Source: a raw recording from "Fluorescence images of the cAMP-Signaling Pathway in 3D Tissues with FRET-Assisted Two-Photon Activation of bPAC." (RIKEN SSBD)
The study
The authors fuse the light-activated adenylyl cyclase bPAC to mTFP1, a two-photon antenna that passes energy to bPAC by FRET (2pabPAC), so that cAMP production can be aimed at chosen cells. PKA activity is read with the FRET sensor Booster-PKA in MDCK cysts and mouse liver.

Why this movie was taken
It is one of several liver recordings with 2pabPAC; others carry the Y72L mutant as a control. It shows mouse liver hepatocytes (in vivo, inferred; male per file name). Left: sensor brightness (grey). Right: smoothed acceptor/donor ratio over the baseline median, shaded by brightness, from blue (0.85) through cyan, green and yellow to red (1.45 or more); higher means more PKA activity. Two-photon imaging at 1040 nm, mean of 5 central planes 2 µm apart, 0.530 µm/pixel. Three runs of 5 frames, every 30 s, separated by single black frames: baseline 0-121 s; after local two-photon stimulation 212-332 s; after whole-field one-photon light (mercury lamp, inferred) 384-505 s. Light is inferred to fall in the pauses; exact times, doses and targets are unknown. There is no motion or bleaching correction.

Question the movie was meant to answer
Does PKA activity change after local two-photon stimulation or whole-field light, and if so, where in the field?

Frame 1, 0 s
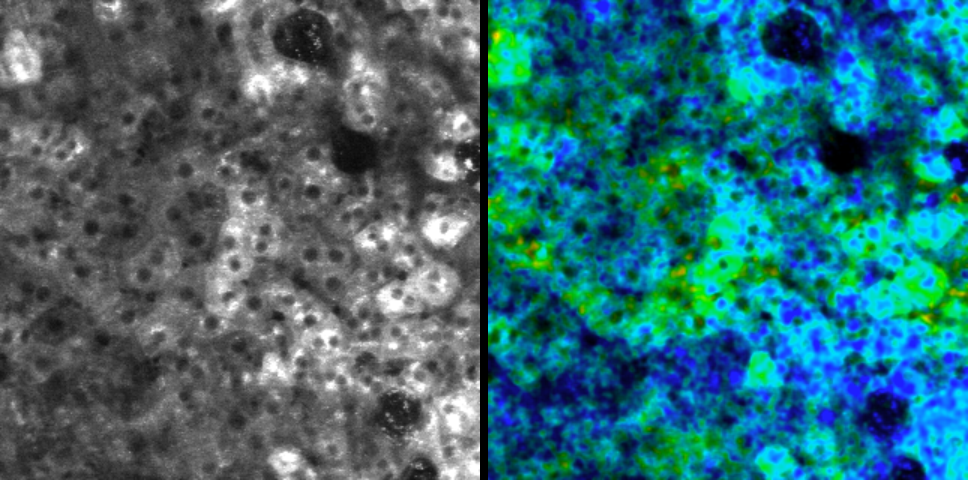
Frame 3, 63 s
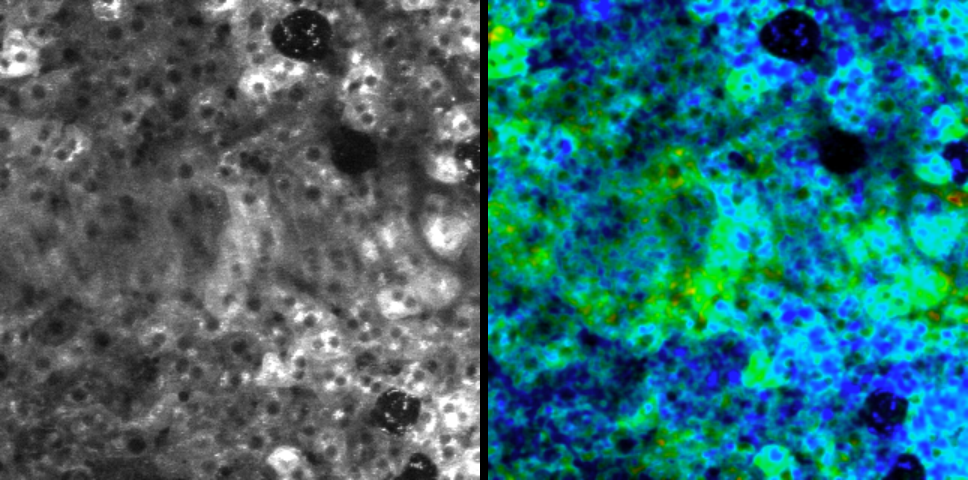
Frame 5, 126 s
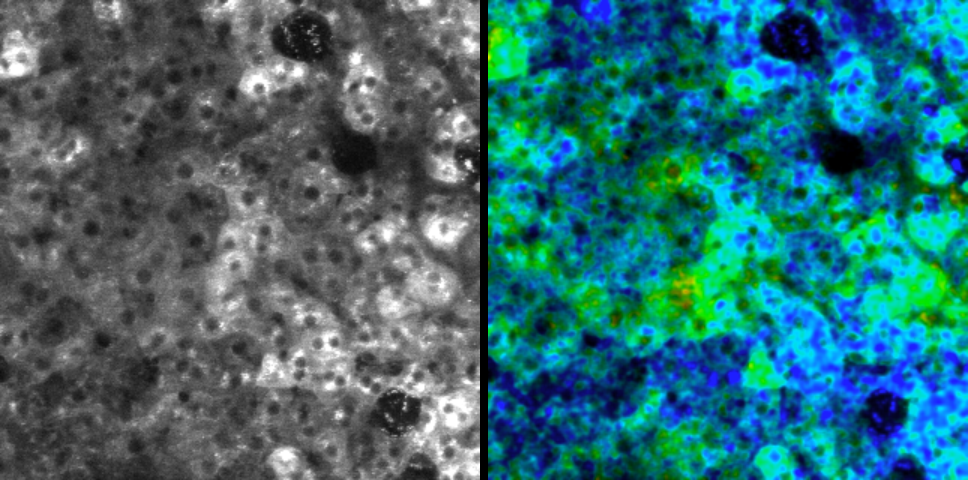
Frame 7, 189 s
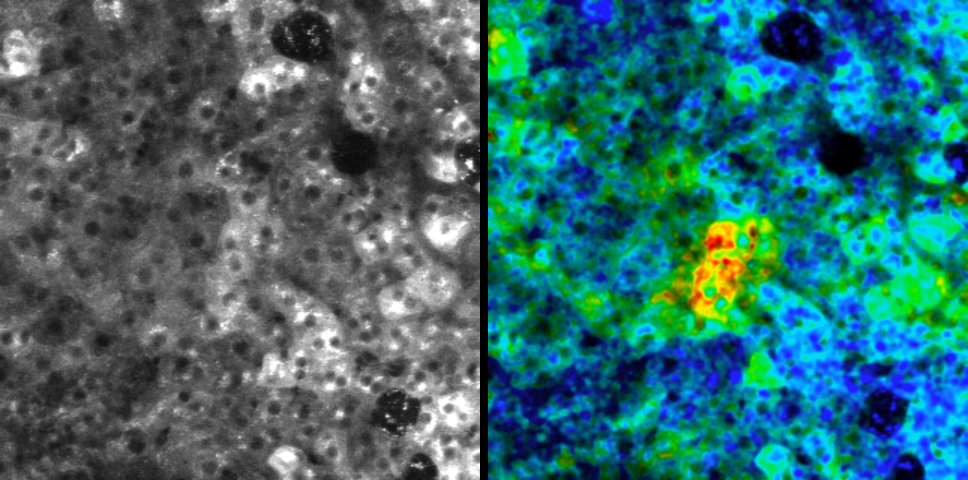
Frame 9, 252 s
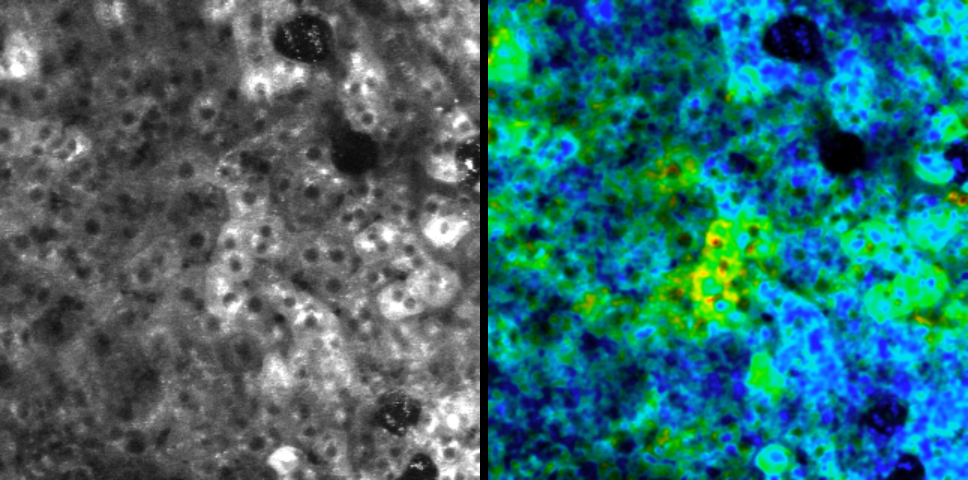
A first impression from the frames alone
The resting PKA map partly predicts which hepatocytes answer whole-field light, and both maps share one tissue-wide border. Seen: the low band already has the lowest ratio at 0 s, with an upper border that crosses both dim and bright cells. In frames 13-14 strong activation largely stops at about the same line. The strip, right-hand patch, left-edge cells and upper-left corner cells start higher and respond strongly. The notes treated the resting border and the response border separately. Because the border exists before the presumed lamp light, uneven lamp light alone cannot explain it. Inference: cells with more 2pabPAC may have more dark cyclase activity and also a larger light response. Alternatives are a real tissue zone, such as a lobular difference in phosphodiesterase or PKA tone, or a fixed optical or spectral bias, including mTFP1 bleed-through, that compresses the ratio there. The match is imperfect: the low single cells and one cell in the upper-right column start low but respond strongly.

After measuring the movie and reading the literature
Resting PKA only weakly tracks light response
In one mouse liver field, one band of tissue is low in resting PKA signal and much of it answers light weakly, but the two edges do not match over most of the field, and among the 66 cells measured above that band resting level shows no detectable link to response.

Tests that would decide the mechanism, an image of 2pabPAC, zone markers and a rotated field, cannot be run. One test came out against my reading: in this movie silent cells do rest lower (8 silent against 54 responding cells, AUC 0.80; map AUC 0.86, shifted-map p 0.012).

The first reader proposed that resting PKA signal partly predicts which hepatocytes answer whole-field light, and that both maps share one border. I decoded the ratio from colour and measured cytoplasm rings around nuclei.

A low-resting band is seen in all five baseline frames. It crosses dim and bright cells and is absent at that height from the median of the other five movies. Much of it, mainly lower right, also responds weakly. Uneven lamp light alone cannot make a band that precedes the light.

The shared border fails over most of the width. For x 160-480 the resting edge lies 22-25 um above the response edge in 15-16 of 16 strips; using the raw frame-13 ratio the gap is about 16 um. At the far left two of four strips coincide. Eight cells between the edges rest low (0.944) yet rise 0.25, 5 of 8 clearly; below, 2 of 9 do.

As a cell-level rule the prediction is weak. Correlation is 0.23 in 88 cells, 0.02-0.15 after brightness and position are removed, and 0.03 (CI -0.21 to 0.27) in the 66 cells above the band. So the link comes from the band; a modest effect elsewhere is not excluded. Of the lowest-resting quarter, 9 of 22 cells respond at or above the median.

It does not repeat cleanly. One of five other movies is positive (0.26) and it turns negative after position control. In the two with clearly silent regions, silent areas do not rest lower beyond chance. Baseline maps correlate in 15 of 15 movie pairs, so part of the resting map is probably instrumental.

The movie averages five planes over about 10 um, smooths the ratio and clips it at 0.85. Averaging can mix cells and blur edges, so it could dilute a true cell link or shift an edge where layers differ in depth; the raw planes are not available. Changing my own smoothing left the offset unchanged, but cannot undo the original processing.

bPAC dark activity remains possible: it raises resting Booster-PKA signal in neurons (PMC8522238). I favour a local overlap of two mostly independent maps (about 60%). Whether patchy 2pabPAC or light delivery shapes the response is untested. The source paper was not found; the record is silent on this.

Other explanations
(1) bPAC dark activity: more 2pabPAC, higher rest, larger response. For: bPAC raises resting Booster-PKA signal in neurons; silent cells rest lower here (p 0.012); other3 cell AUC 0.62, p 0.06 and raw rho 0.26. Against: other3 and other4 map AUC 0.55 and 0.48; no link after position control; low-resting wedge cells that respond. The deciding test, a 2pabPAC/mTFP1 image, cannot be run. About 15%.
(2) Tissue or lobular zone with different PDE, PKA tone or cyclase expression. For: field-specific band crossing dim and bright cells, p 0.012. Against: offset edges, strongly responding single cells low in the band, no markers, one field. About 15%.
(3) Optical or spectral compression or display floor. For: shared baseline pattern; about 4% of pixels at the 0.85 floor. Against: dropping clipped cells changes little (0.30 to 0.23), and the low-resting wedge responds. About 7%.
(4) Lamp profile alone. Cannot create a resting band; may shape the response edge (other4 and other5 response maps r 0.53), but bright cells below the band respond. About 3% as the whole account.

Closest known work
PMC8522238 (opened, passages), nearest: bPAC co-expression raises resting Booster-PKA ratio in the dark in hippocampal neurons. Same: bPAC and sensor. Differs: neurons, groups with and without bPAC, no per-cell prediction of light response in the passages read, no liver. Left as new: only the one-field overlap of a low-resting band with silent cells, cause unknown. PMC13360413 (searched within): no match for 2pabPAC or Booster. PMC12304247 (abstract only): AAV capsid zone preferences in human liver; only a lead for patchy expression, since delivery here is unknown.

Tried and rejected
Missing tests that cannot be run: 2pabPAC/mTFP1 image, zone markers, rotated field, liver without bPAC (no such control among the listed movies). Rings around dark nuclei replaced cell outlines. Hue was decoded assuming a linear scale. Regression to the mean was avoided by separate baseline frames. A first settings sweep included high thresholds leaving as few as 5 cells and crashed; it was replaced by a check. Frames shifted up to 6 px in other2 and 4.5 px in other5, weakening those.
Measurements against my reading: main AUC 0.80/0.86, p 0.012; main rho CI above zero; other3 raw rho 0.26 and, above y 345, 0.20-0.35; upper-field map r 0.28 (other2), 0.42 (other3), 0.41 (Y72L) against 0.14 in main, not tested against shifts; Y72L residual map r 0.28, p 0.005, with cell rho -0.05 to 0.30 over settings; adjusted cell correlations positive in main (0.02-0.15) and other4 (0.02-0.23). Adjusted correlations were negative in other2, other3 and other7 at all settings, which I do not interpret. One listed movie (Y72L 20200714) was not opened.

